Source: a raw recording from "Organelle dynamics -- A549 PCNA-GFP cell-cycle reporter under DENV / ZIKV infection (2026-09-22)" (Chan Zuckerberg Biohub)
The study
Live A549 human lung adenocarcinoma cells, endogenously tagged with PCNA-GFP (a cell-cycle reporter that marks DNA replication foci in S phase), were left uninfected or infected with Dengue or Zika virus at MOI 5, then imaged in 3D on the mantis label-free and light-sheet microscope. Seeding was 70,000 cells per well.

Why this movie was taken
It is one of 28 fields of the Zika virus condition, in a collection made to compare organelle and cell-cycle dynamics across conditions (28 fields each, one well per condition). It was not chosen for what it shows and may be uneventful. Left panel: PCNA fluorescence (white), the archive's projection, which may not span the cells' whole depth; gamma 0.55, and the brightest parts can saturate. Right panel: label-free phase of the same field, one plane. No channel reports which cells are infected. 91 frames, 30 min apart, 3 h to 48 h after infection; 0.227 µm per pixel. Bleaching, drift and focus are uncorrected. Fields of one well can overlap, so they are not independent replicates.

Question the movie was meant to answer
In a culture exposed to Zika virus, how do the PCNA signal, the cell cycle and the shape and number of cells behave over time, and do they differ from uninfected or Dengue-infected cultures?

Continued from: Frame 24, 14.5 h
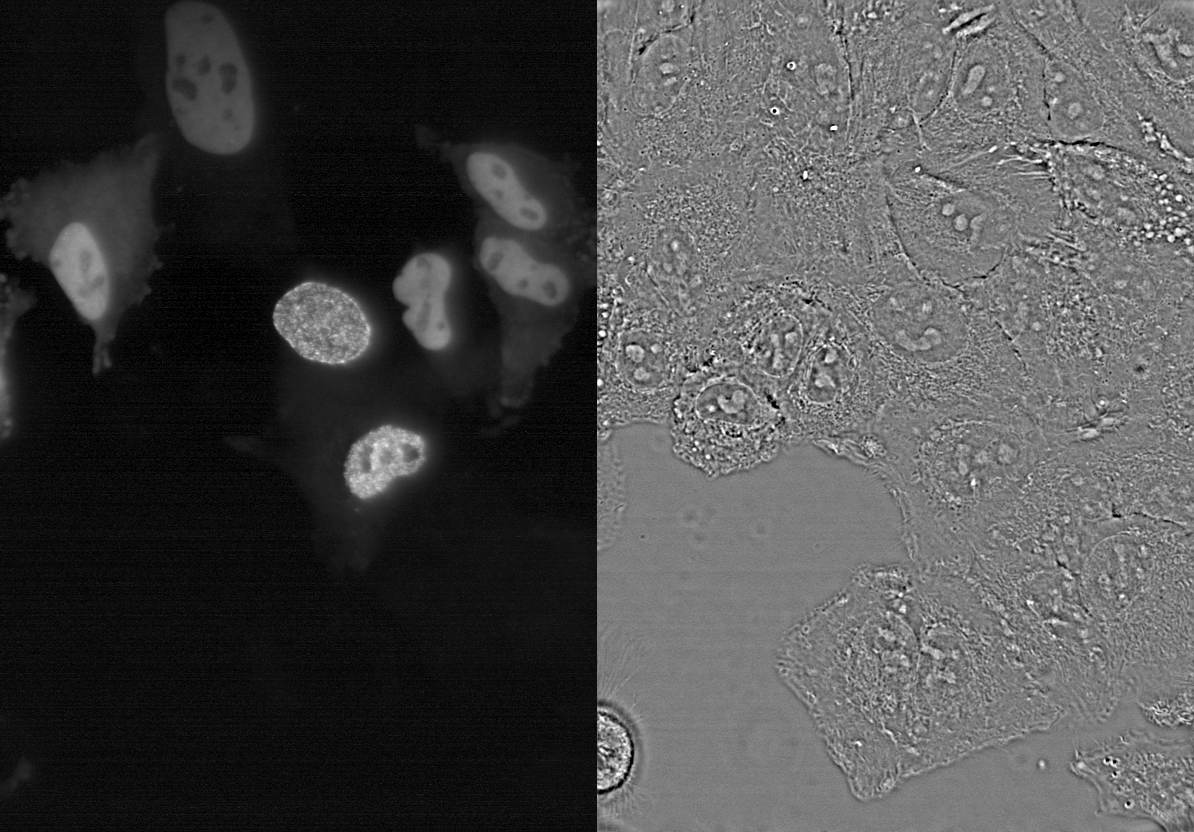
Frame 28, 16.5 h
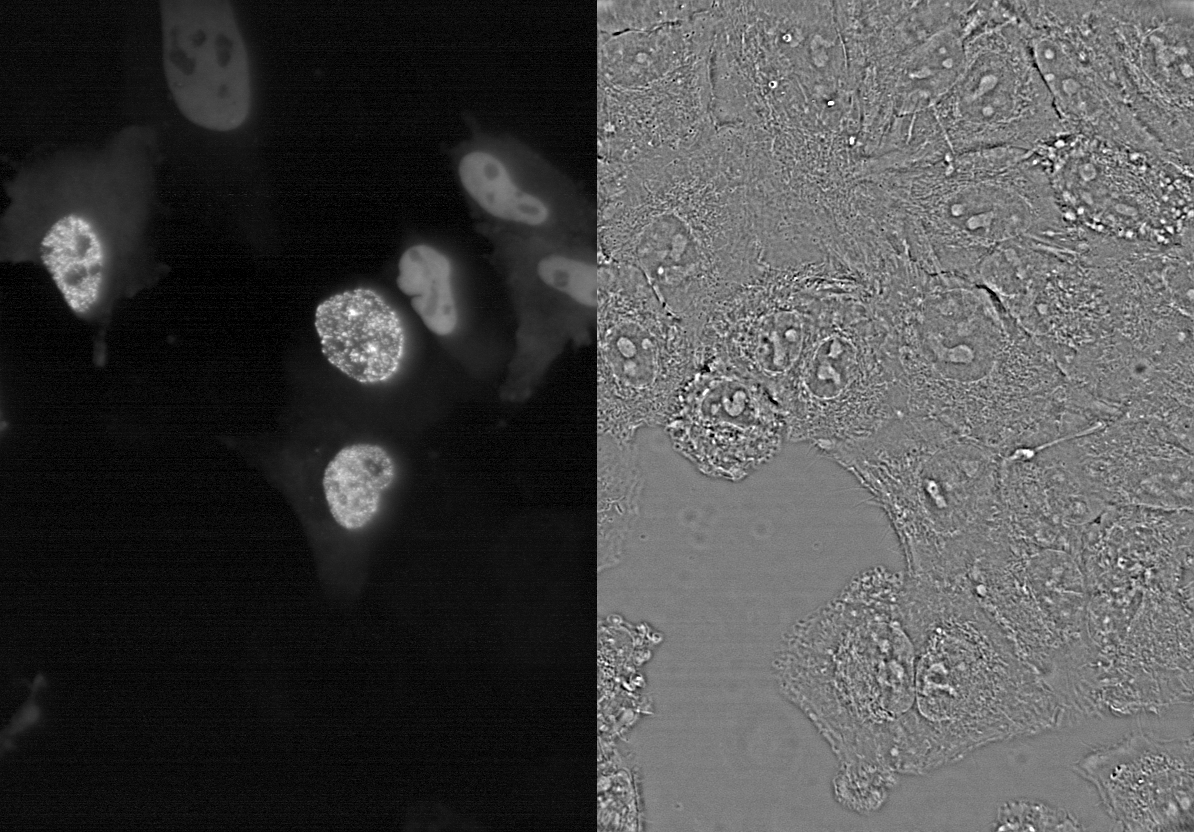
A third labelled cell in this field begins replicating its DNA. The tailed cell's nucleus is smooth at 14.5 h, has foci by 15.0 h and is packed with PCNA clumps by 15.5 h, so clamps loaded quickly as origins fired and it was in G1 before. It is the daughter of the brightest labelled cell that spread and grew a tail by 12.0 h, and it has been in view since that division at about 9.5 h, so its G1 lasted only about 5.5 h.

The oval nucleus moves from mid toward late S. Its fine foci thin out and bright clumps gather inside the lined rim by 16.0 to 16.5 h, about 9.5 h after they became dense. The notched nucleus keeps fine, crowded foci while its notch shallows, so it lags in S. The lobed and paired nuclei stay smooth.

The round edge cell gives way to spread cells by 15.0 h, probably daughters. A weakly labelled cell in the monolayer rounds on retraction fibres at 15.5 h with diffuse PCNA throughout and is flat by 16.0 h, probably a rapid mitosis, although I cannot clearly identify its daughters. The granule-rich upper cell persists without rounding.

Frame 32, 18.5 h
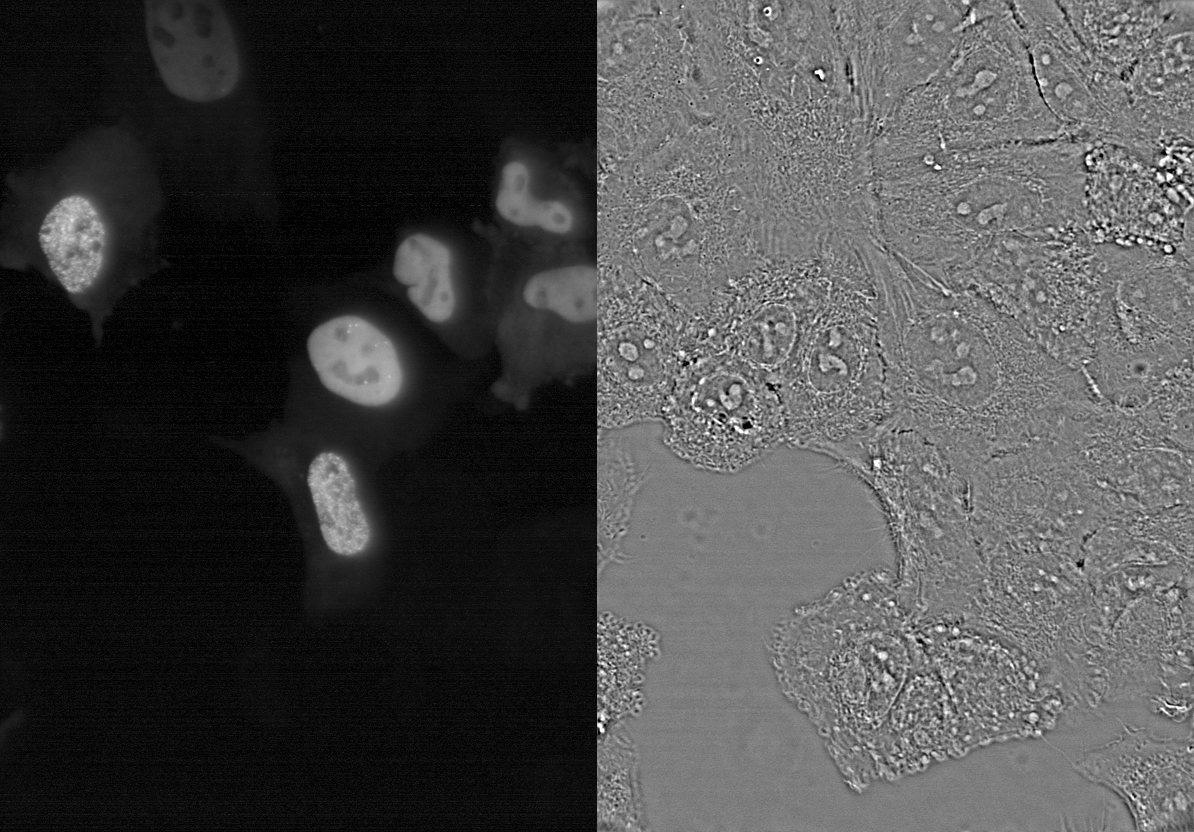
The oval nucleus completes nearly all its DNA replication, running from late S to the threshold of G2. Its PCNA gathers into large, separate clumps by 17.5 h while the nucleoplasm between them darkens, so most visible clamp is on DNA, probably in late-replicating heterochromatin. By 18.0 h unloading has refilled the nucleoplasm and exposed the nucleolar gaps, and at 18.5 h a few specks remain. Its visible S phase has lasted about 11 to 11.5 h, giving no sign of a replication stall, though this is one cell of unknown infection status.

The notched nucleus elongates and still holds crowded foci, so it has not left S, but their contrast has dropped by about a third since 11 h without any rim or clump pattern. The tailed cell also stays in S, its foci becoming finer and more even. The granule-rich cell draws in and its nucleus bends sharply with smooth PCNA, suggesting mechanical deformation; stress or infection remains possible.

An unlabelled island cell loses its nucleoli at 17.0 h, rounds on retraction fibres at 17.5 h and is two flat cells split by a cleft at 18.0 to 18.5 h, so it probably divided. Another rounds at the corner at 18.0 h; its fate is unclear.

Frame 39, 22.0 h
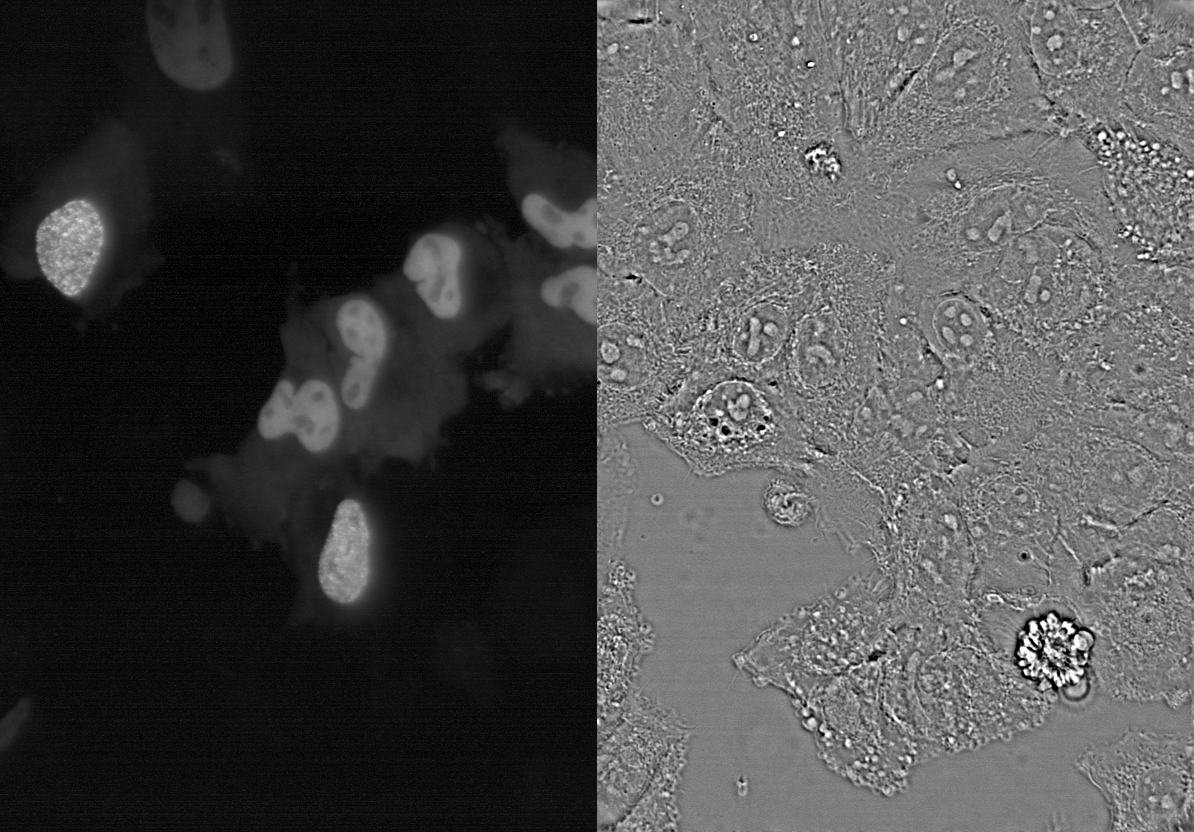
The oval nucleus finishes replicating and its cell divides, the third short G2 followed here. The last PCNA specks go by 19.5 h, and at 20.0 h the nucleolar gaps blur, as expected of prophase. By 21.0 h there are two dim nuclei in blebbing cytoplasm still rich in PCNA, so mitosis took about an hour. By 21.5 h the nuclei brighten around clear nucleolar gaps, consistent with sealed envelopes importing PCNA, and the blebs retract. Both early G1 nuclei are strongly lobed, so the lobed nuclei seen since 3 h might also stem from envelope reassembly. A round PCNA-containing body enlarges at one daughter's tip, probably a large bleb or cytoplasmic fragment.

The tailed cell's nucleus keeps crowded foci. The notched nucleus, about 11 h into S, has foci at less than half their first contrast.

In the unlabelled island, one cell draws in at 20.0 h, is round at 20.5 h and is two bodies at 21.0 h that flatten by 21.5 h, probably a division. Beside it another cell collapses in place within 30 min: at 21.5 h it is a refractile, blebbed sphere on retraction fibres over newly bared substrate. It persists and is probably dying; infection is unproven.

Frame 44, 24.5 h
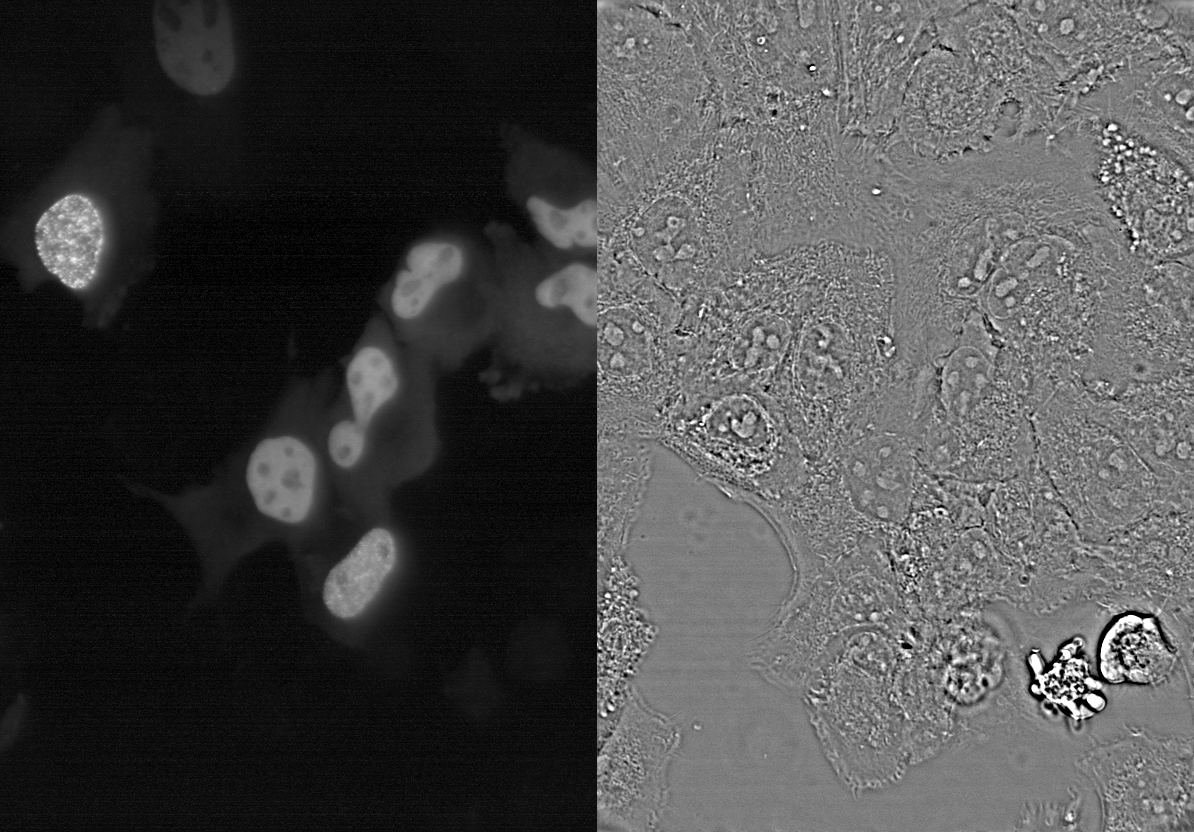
Two unlabelled cells at the island's edge now look to be dying. The cell suspected at 22.0 h collapses into a spiky, refractile body that never respreads. A neighbour draws in on retraction fibres at 23.0 h, is a blebbed sphere by 23.5 h and swells one smooth bleb by 24.5 h. Apoptosis fits the first best; the second could still be a mitotic cell. At high dose, Zika is reported to drive A549 cells into apoptosis by 48 h (cited in PMC7349056), but crowding or background death could look the same.

The new daughters settle into G1. One nucleus smooths from lobed to oval by 24.0 h, probably as import expands it, while its sister stays two-lobed across a thinning bridge. The round body at the tip is gone by 22.5 h, so it was probably a retracting bleb.

The tailed cell's foci coarsen and line the rim, suggesting mid to late S about 9 h in. The notched nucleus, 13.5 h after its foci appeared, has lost over half their contrast and about a quarter of its PCNA without forming rim or clump patterns, so its replication looks slowed or failing. An upper unlabelled cell loses visible nucleoli around a chromosome-like band at 24.0 h, probably in mitosis.

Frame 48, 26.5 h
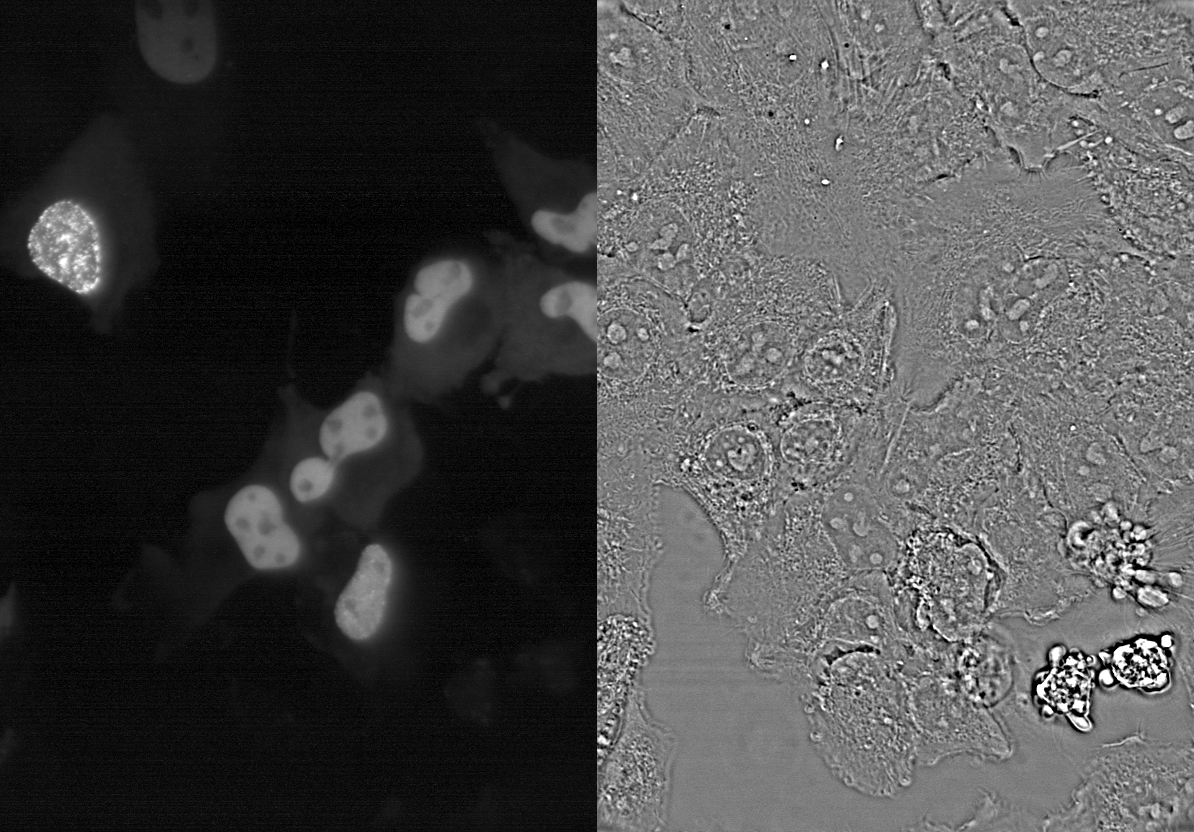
Death and division now proceed side by side. The second suspect at the island's edge stays a refractile sphere through 26.0 h and by 26.5 h has broken into blebs beside the earlier corpse, which favours apoptosis over my mitotic alternative. A third unlabelled cell nearby becomes a blebbed cluster within 30 min at 26.5 h; this may be death too, but violent cytokinesis is not excluded. Such clustering would fit spreading Zika damage, though local stress could also explain it.

Meanwhile an unlabelled cell beside the monolayer gap rounds on retraction fibres around a chromosome-like band at 25.5 h, and two small daughters lie there by 26.0 h, already flattening with visible nuclei.

The tailed cell's PCNA merges into larger clumps along the rim and interior, placing it in later S about 11 h in. The notched nucleus does the opposite: its mottling keeps fading and its PCNA is down by over a third, with no clumps after 15.5 h. Neighbouring nuclei hold their signal, so bleaching is not the cause. One G1 daughter's nucleus indents again while its sister keeps its bridge, suggesting mechanical forces also shape these nuclei during interphase.

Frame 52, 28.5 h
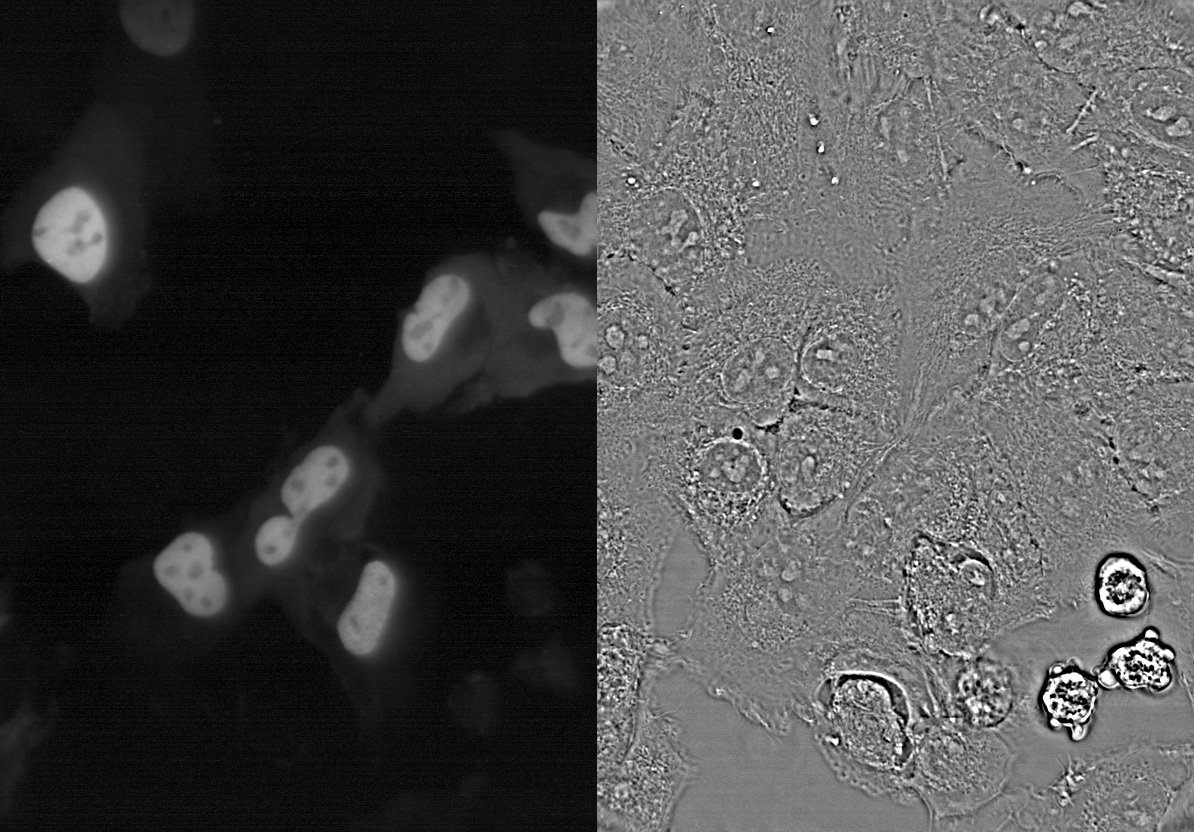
The tailed cell completes DNA replication and enters G2. Its PCNA clumps stand apart by 27.5 h; at 28.0 h fewer remain while freed clamp refills the nucleoplasm, and by 28.5 h the nucleus is smooth around clear nucleolar gaps. S phase took about 13 to 13.5 h, somewhat longer than the oval nucleus's, with no terminal stall. The notched nucleus keeps only faint mottling after 17.5 h and about half its early PCNA, and it has shown no late clumps, so its replication is very slow, stalled or being abandoned; PCNA alone cannot say which.

The third unlabelled suspect is dying, not dividing: its blebs draw in by 27.0 h and it shrinks to one compact, refractile sphere by 28.5 h, without daughters. The two older corpses stay beside it. A neighbouring island cell contracts behind a widening crescent-shaped edge, perhaps before mitosis or as early injury.

Meanwhile the labelled G1 daughters shift toward the monolayer gap as its margin advances over bare substrate, and the thin nuclear bridge survives this movement. Death therefore remains local, and whether Zika drives it is unproven.

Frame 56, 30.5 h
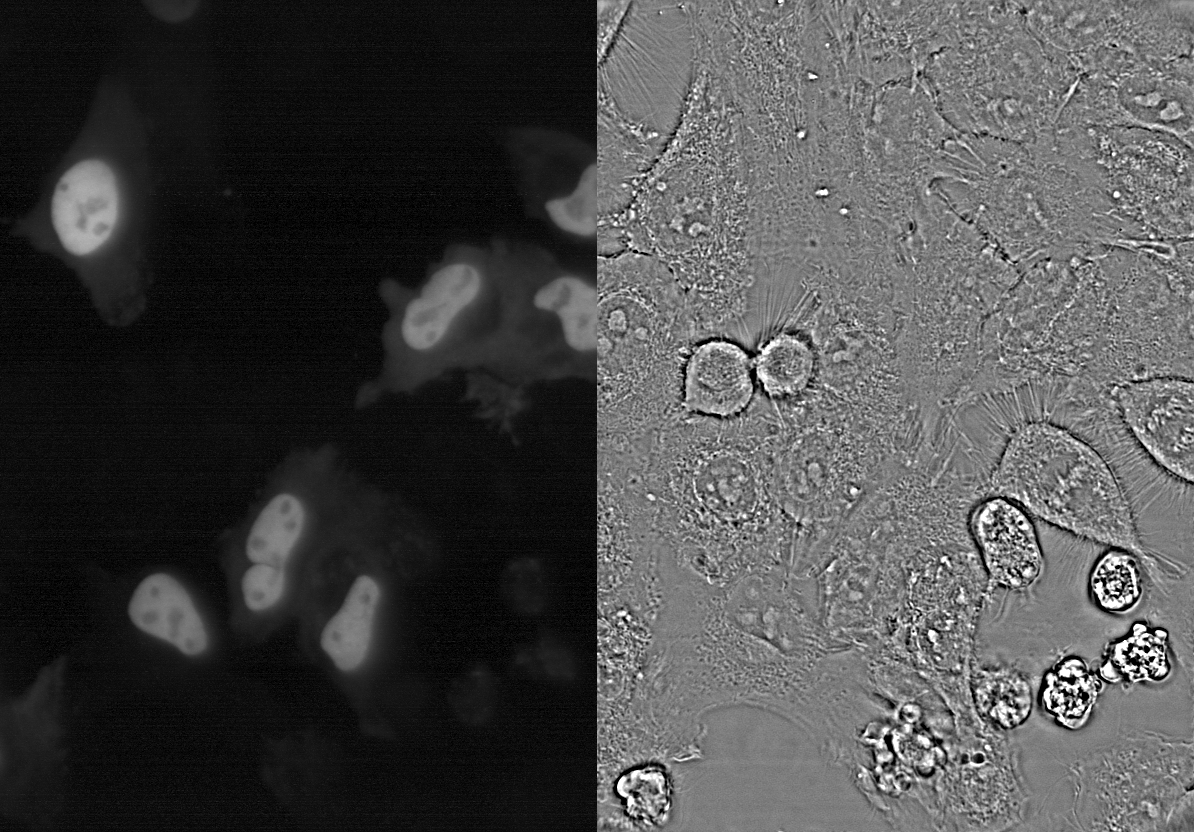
Cell death is spreading among the unlabelled cells. A cell above the three corpses becomes a blebbed cluster at 29.5 h and is probably the compact, refractile oval seen by 30.5 h, while a separate body appears at the far patch margin at 30.0 h and stays collapsed. The crescent-edged cell breaks into blebs between 30.0 and 30.5 h, favouring early injury over my premitotic suggestion. Apoptosis fits, and the timing is compatible with Zika killing, but infection is unproven.

Division continues nearby: a cell draws in on retraction fibres at 30.0 h and is two touching round daughters at 30.5 h. Two more contract beside the corpses, entering mitosis or failing.

The notched nucleus loses its PCNA mottling by about 29.5 h, 18.5 h after its foci appeared. It never formed the late clumps seen in the oval and tailed nuclei, and its PCNA halved, whereas the oval nucleus's more than doubled through S. Replication therefore more likely faded out than finished normally, though a slow finish is possible. The tailed cell stays smooth for 2 h, already a longer G2 than the three followed earlier. The bridged daughter's nuclear lobes draw together, still with smooth PCNA.

